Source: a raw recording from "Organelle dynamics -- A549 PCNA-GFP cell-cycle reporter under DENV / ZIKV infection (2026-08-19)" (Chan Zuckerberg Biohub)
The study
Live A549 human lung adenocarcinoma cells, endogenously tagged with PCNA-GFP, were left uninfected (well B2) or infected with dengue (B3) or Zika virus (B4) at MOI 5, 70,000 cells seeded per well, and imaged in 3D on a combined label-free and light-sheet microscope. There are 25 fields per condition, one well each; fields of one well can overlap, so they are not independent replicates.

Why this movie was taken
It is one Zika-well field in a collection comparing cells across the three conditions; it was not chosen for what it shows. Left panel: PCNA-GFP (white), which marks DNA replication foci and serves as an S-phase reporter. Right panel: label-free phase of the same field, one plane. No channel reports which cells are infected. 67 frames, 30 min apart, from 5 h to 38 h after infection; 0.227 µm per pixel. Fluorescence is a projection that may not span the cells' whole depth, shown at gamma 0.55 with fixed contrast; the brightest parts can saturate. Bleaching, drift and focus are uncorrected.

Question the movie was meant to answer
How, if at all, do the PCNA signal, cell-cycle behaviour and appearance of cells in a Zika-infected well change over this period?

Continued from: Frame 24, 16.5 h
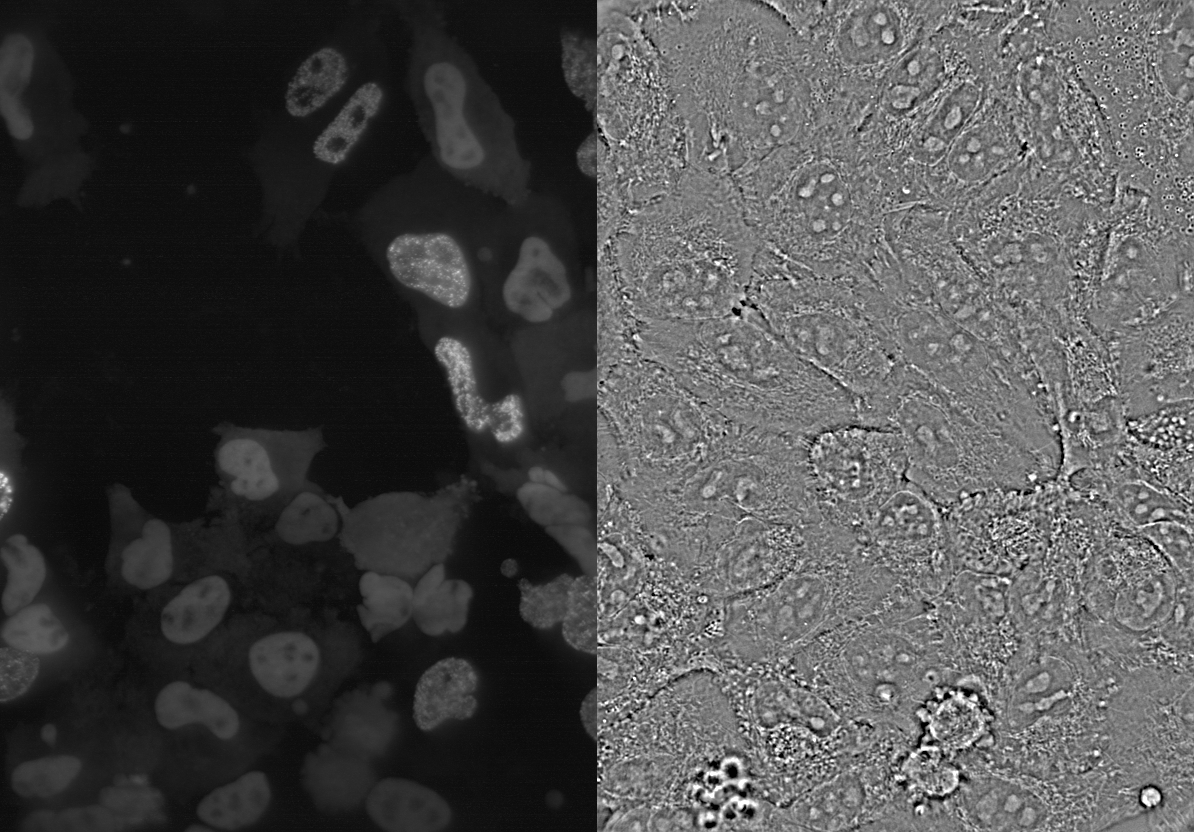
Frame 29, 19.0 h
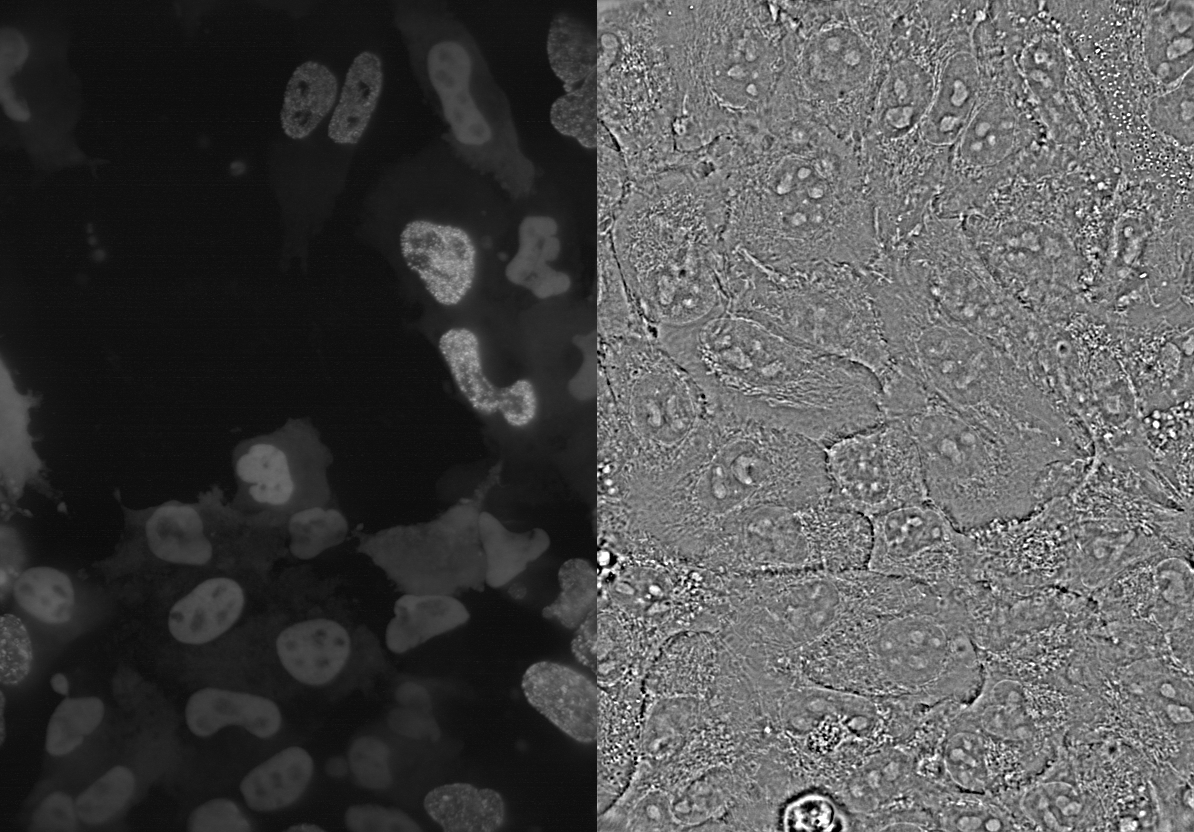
The cells that entered S phase are still copying their DNA. The top pair has held foci for about 4.5 h, the U-shaped nucleus for about 3.5 h and the large one above it for at least 2.5 h. Persistent, nucleus-wide PCNA loading favours true replication over brief repair, though replication stress remains possible.

The lower dividing cell's daughters stop blebbing and spread by 17 h, and faint nuclei reappear by 19 h. The earlier central daughters keep smooth PCNA, consistent with G1 sisters. No new PCNA-positive division is clear, but few cells were late enough in S to supply one, so this is not evidence of arrest.

The bottom blebbed cell collapses into a compact, refractile body, strengthening the death reading. The granular oval instead spreads into an angular shape, again without any nucleus. It is not a cell rounded for mitosis but probably the anucleate fragment from the 9 h division, which can still adhere and change shape some ten hours later.

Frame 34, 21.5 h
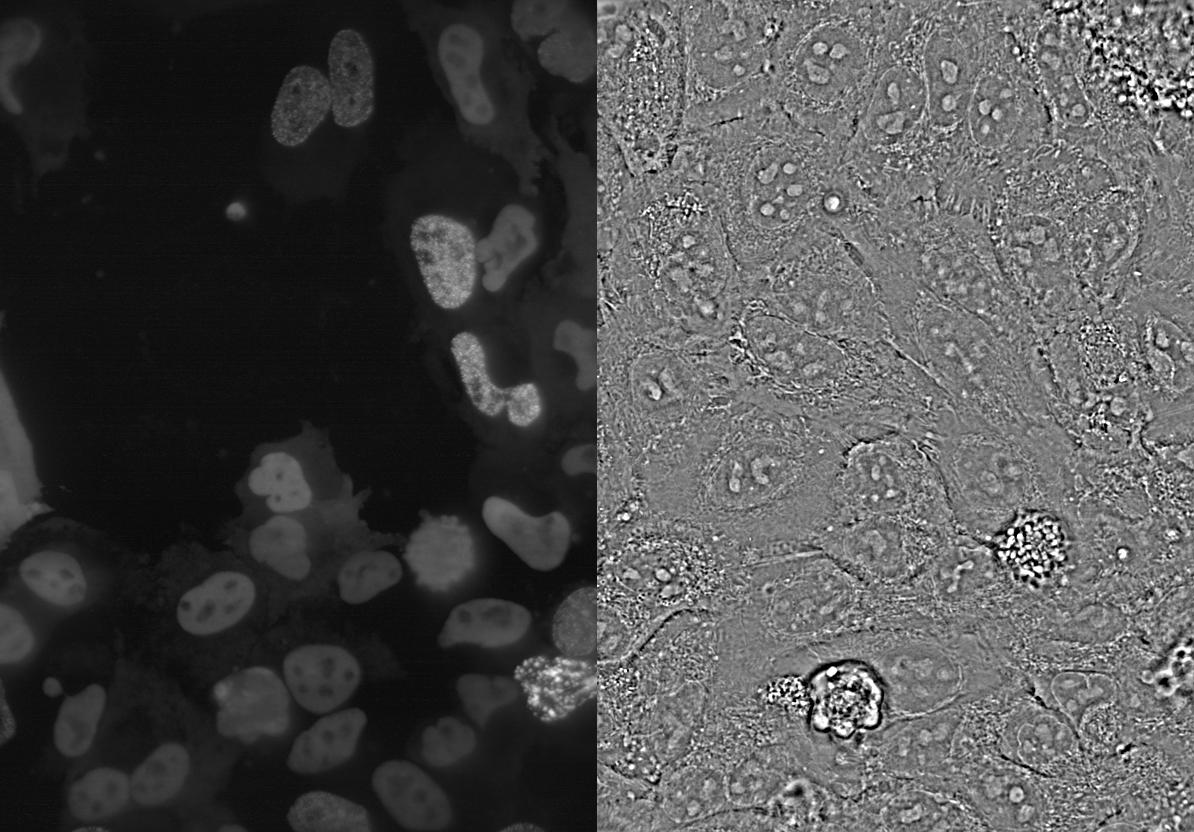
Cell death is now overtaking division as the main visible change. The angular, nucleus-free fragment stays spread until 20.5 h, blebs over its whole surface at 21 h and contracts into a ball by 21.5 h, some twelve hours after it was pinched off. A lower interphase cell with smooth PCNA also collapses: it has retracted and blebbed by 20 h, then swells into larger blebs without forming daughters, which favours death over mitosis. An upper-right cell begins similar blebbing at 21.5 h.

The lower right-edge nucleus coarsens its foci, as in late S, but shrinks and becomes jagged from 21 h beside a blebbing margin, so it may instead be dying mid-replication. The top pair, the U-shaped nucleus and the large one above it still hold foci, so replication probably continues.

In other work Zika-infected A549 cells shrank, blebbed and activated caspases when RIG-I sensing was removed, whereas intact A549 cells survived low virus doses [PMC7349056]. The morphology here fits apoptosis, but stress or phototoxicity could also contribute.

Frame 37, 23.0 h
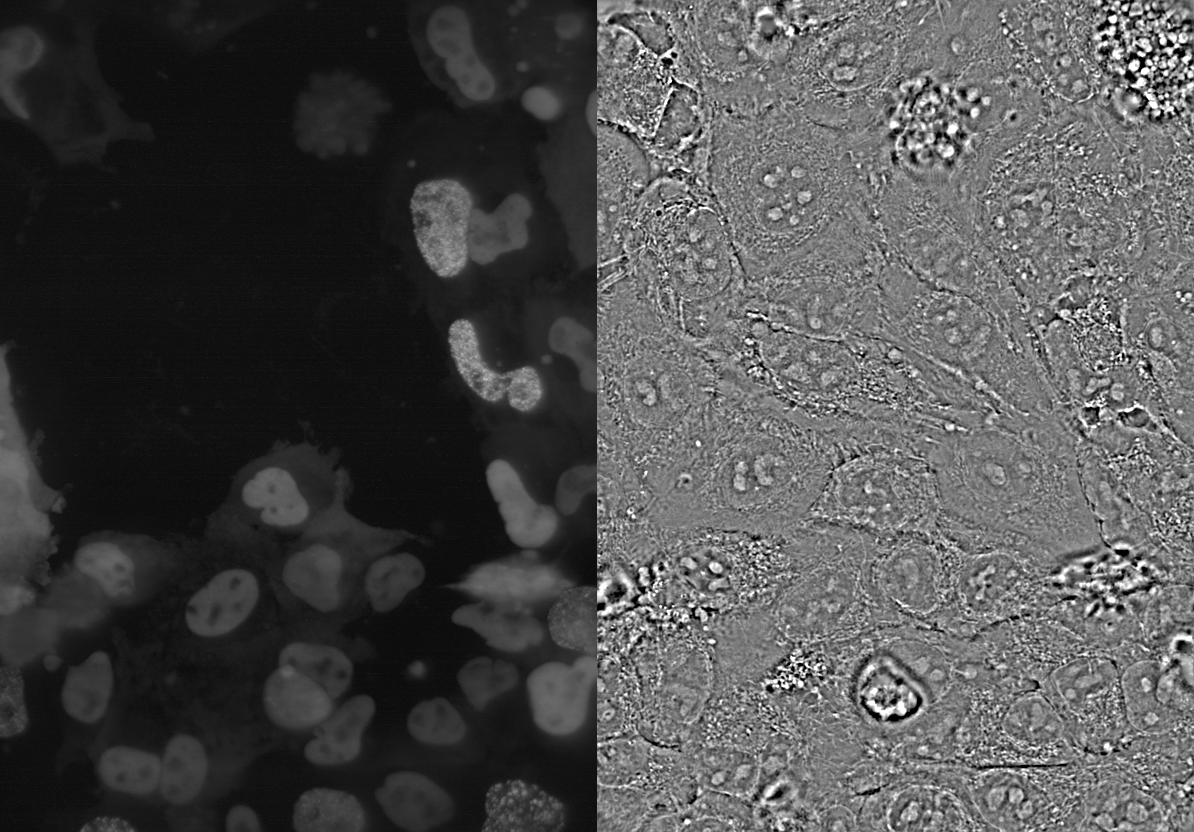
The paired-nucleus cell at the top collapses while still replicating its DNA. Both nuclei hold fine PCNA foci at 22 h, but by 22.5 h their outlines are gone and one intensely blebbing body holds faint, diffuse PCNA. Going from foci to this state within 30 min, with no smooth G2 stage, favours death over mitosis. Losing both nuclei into one body also supports the binucleate reading.

The nucleus-free fragment that contracted at 21.5 h elongates by 22 h and becomes a pointed spindle, still with PCNA throughout. Its contraction was not terminal, and cytoplasm alone can evidently still re-spread. On the left, a neighbour now shows PCNA in the cytoplasm around its nucleus, perhaps an early loss of nuclear retention.

The right-edge nucleus drops its coarse foci by 22.5 h and becomes smooth; it may have finished S phase, though a refractile margin keeps death possible. The U-shaped and large nuclei keep their foci, so S phase and death coexist. A viral cause remains unproven.

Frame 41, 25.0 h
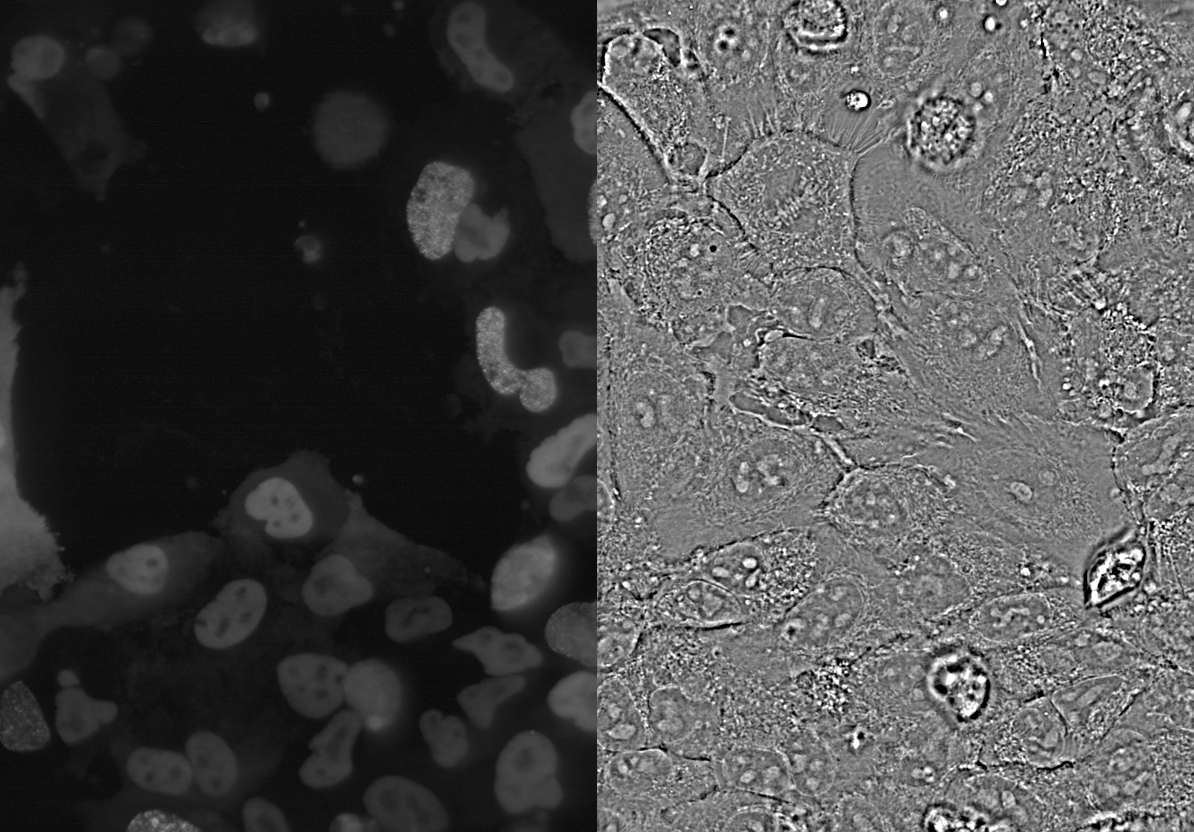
Replication, mitosis and death continue side by side. A lower-right nucleus with large, late-S foci keeps them until 24 h, then by 24.5 h shows smooth PCNA with a few specks, so it has finished copying and entered G2. The U-shaped and large nuclei still carry foci after about 9.5 and 8.5 h, a plausible S-phase length rather than a clear stall. A PCNA-negative cell at the top, in interphase at 23 h, has its chromosomes aligned in a plate at 23.5 h. Above the centre, another loses its nucleoli by 24.5 h and at 25 h holds a narrow streak that is probably a plate, so mitotic entry is still possible 25 h after infection.

The collapsed paired-nucleus cell loses its large blebs and shrinks into a granular sphere with diffuse PCNA and no daughters, confirming death over mitosis. The spindle-shaped fragment contracts again into a refractile, PCNA-filled body, and a flat cell at the bottom abruptly blebs at 24 h. The left neighbour with cytoplasmic PCNA keeps a PCNA-richer nucleus and stays spread, so leakage need not mean imminent death. Which deaths are viral remains unknown.

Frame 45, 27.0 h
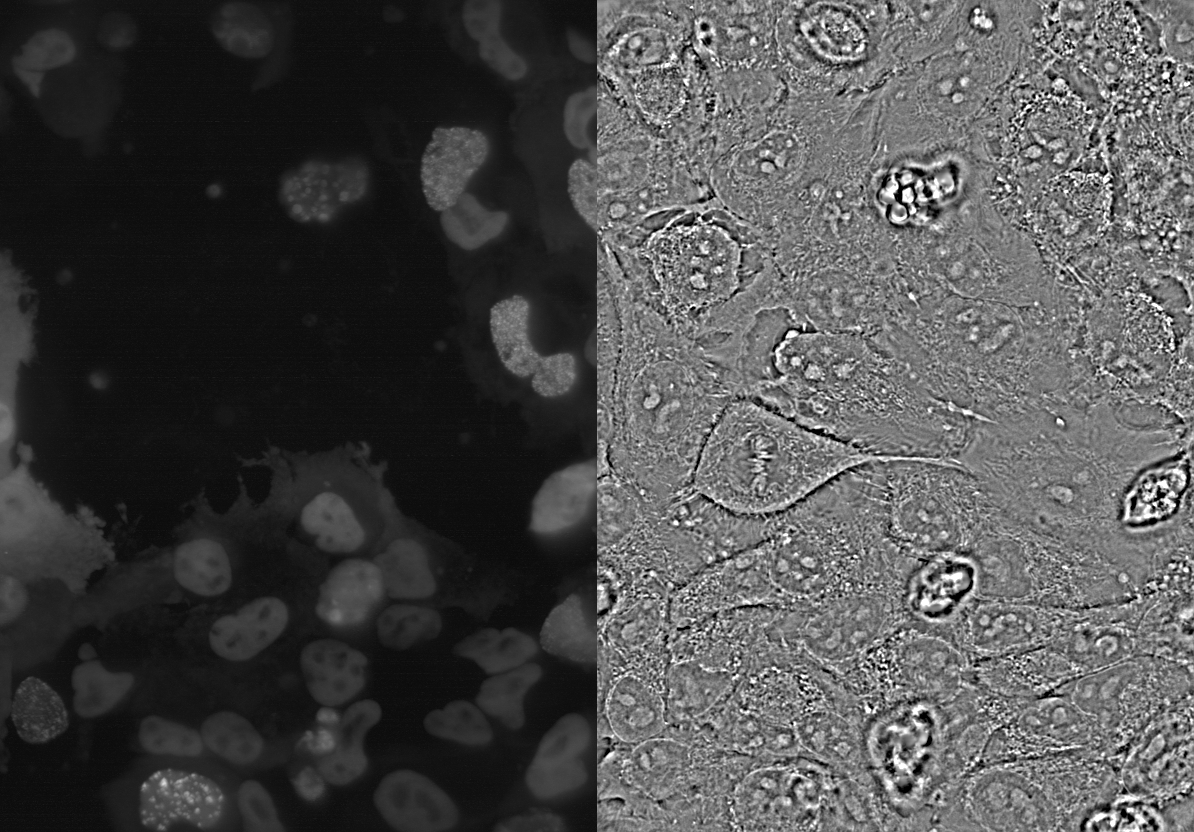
Dividing cells still complete mitosis alongside advancing death. The PCNA-negative cell with the probable metaphase plate at 25 h is cleaving by 25.5 h and leaves two spread interphase cells with nucleoli by 26 h, supporting that reading. Below it, another PCNA-negative cell still has an interphase nucleus at 26.5 h but aligns its chromosomes in a plate by 27 h while keeping a long attached tail.

The dead paired-nucleus cell now disassembles: its diffuse PCNA turns patchy from 26 h and its body breaks into refractile lobes, suggesting late apoptotic fragmentation rather than replication foci. The cell that blebbed near the bottom at 24 h probably follows, its PCNA condensing into a bright mass at 26.5 h and several pieces by 27 h.

The U-shaped and large nuclei keep foci after about 11.5 and 10.5 h; slowed replication is becoming possible, but not established. A bottom nucleus brightens into coarse late-S-like foci. Spread cells with cytoplasmic PCNA extend ruffled margins, so this distribution is compatible with active motility.

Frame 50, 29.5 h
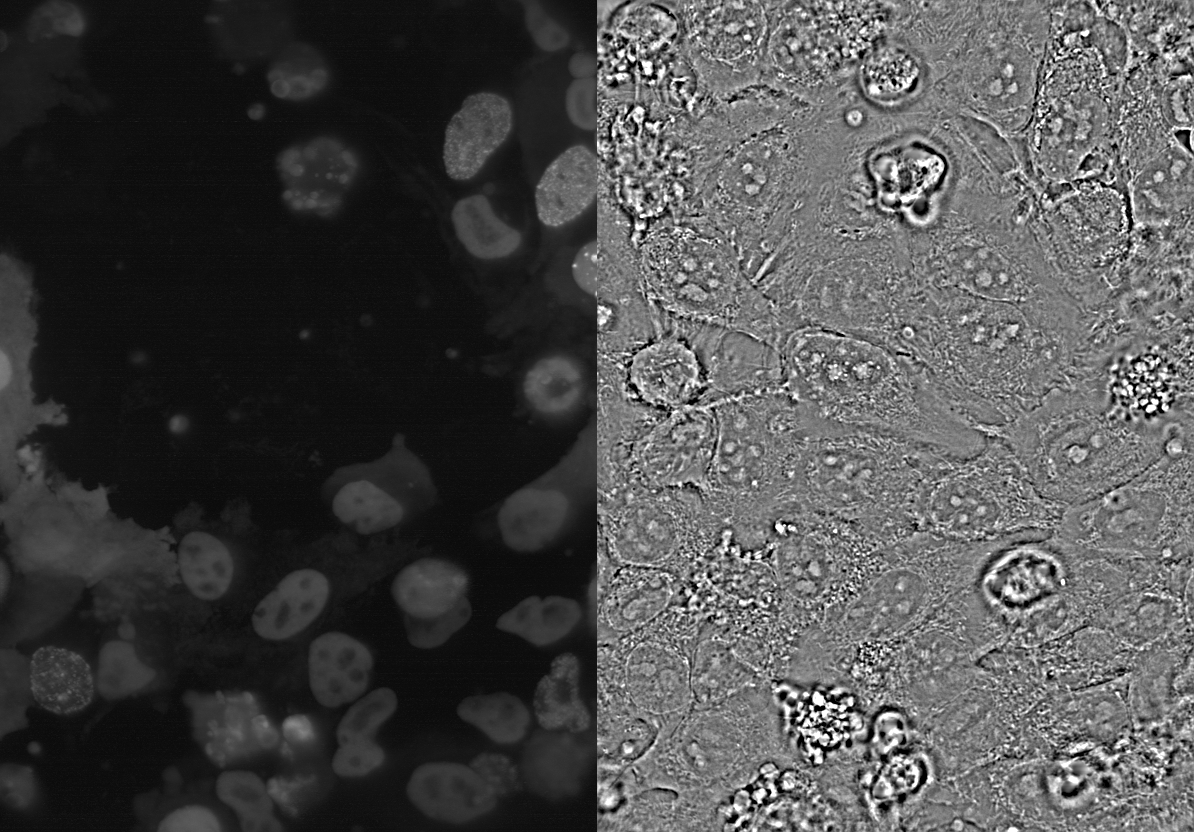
Death now reaches cells in different cell-cycle states. The U-shaped nucleus, still full of replication foci at 27.5 h, loses them by 28 h as its cell erupts in blebs; by 29.5 h its PCNA fills a compact rounded body and no daughters have formed. Roughly 12 h of S phase thus ended in death. Two smooth neighbouring nuclei near the bottom give way by 28.5 h to one blebbing, PCNA-filled body, suggesting a binucleate cell, so active replication is not required for collapse. Cells without visible PCNA-GFP on the left also bleb by 29.5 h.

Division persists beside this. The lower-right nucleus that entered G2 by 24.5 h has lost its boundary by 27.5 h, its PCNA filling a large rounded cell, and by 28 h two blebbing bodies, probably daughters, replace it: a G2 of about 3 h. The tailed metaphase cell has left two interphase cells by 28 h, and another PCNA-negative cell with a plate at 29 h is two rounded daughters by 29.5 h.

The large nucleus keeps fine foci after about 13 h, making slowed replication more plausible. A second speckled nucleus moves into view at the right edge, already replicating. A lower-right nucleus abruptly becomes crumpled and coarsely speckled at 27.5 h, which could be S-phase loading or replication stress. Accelerating death fits Zika's known cytopathic effect, but infection remains unassigned.

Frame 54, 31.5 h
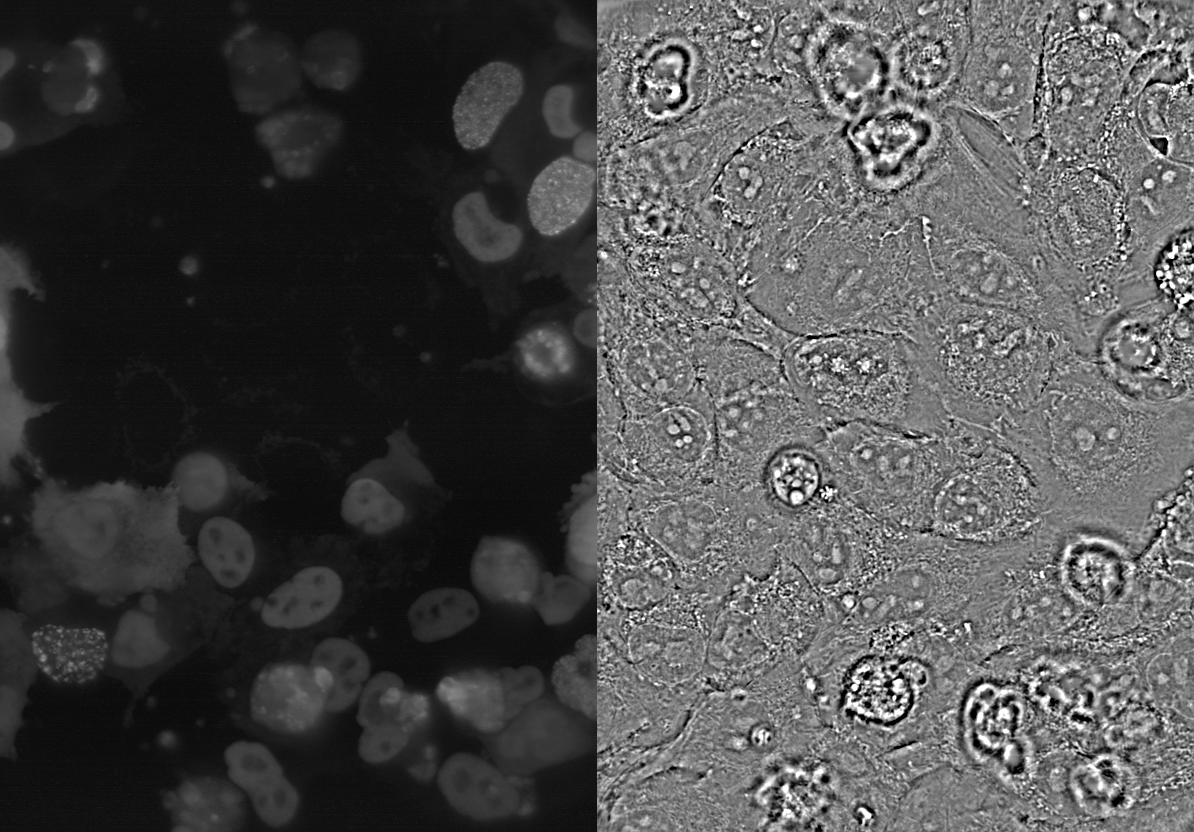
Dying cells move further into disassembly while a few nuclei keep copying DNA. A body near the cytoplasmic-PCNA cells, blebbing at 29.5 h, is a granular ball by 30 h and a compact sphere with diffuse PCNA by 31.5 h. It has shifted over its neighbours, as if weakly attached. At the right edge the collapsed U-nucleus cell's PCNA gathers into bright clumps as its blebs subside, probably late apoptotic condensation rather than replication, and it still forms no daughters. An older dead body, probably the cell that collapsed near 20 h, slides aside and exposes an intact interphase nucleus. A bright blebbed body appears at lower right at 30 h, but the nuclei around it persist, so it may have drifted in.

A lower-right daughter from the 28 h division stays rounded until about 30.5 h and spreads by 31.5 h with PCNA still diffuse, a slow mitotic exit. The lower-left S-phase nucleus coarsens and brightens its foci, consistent with mid-to-late S. The large upper-right nucleus keeps fine foci after about 15 h without that progression, strengthening the case for slowed replication. The crumpled nucleus remains speckled after four hours, making imminent death less likely. No new PCNA-positive mitosis is clear.

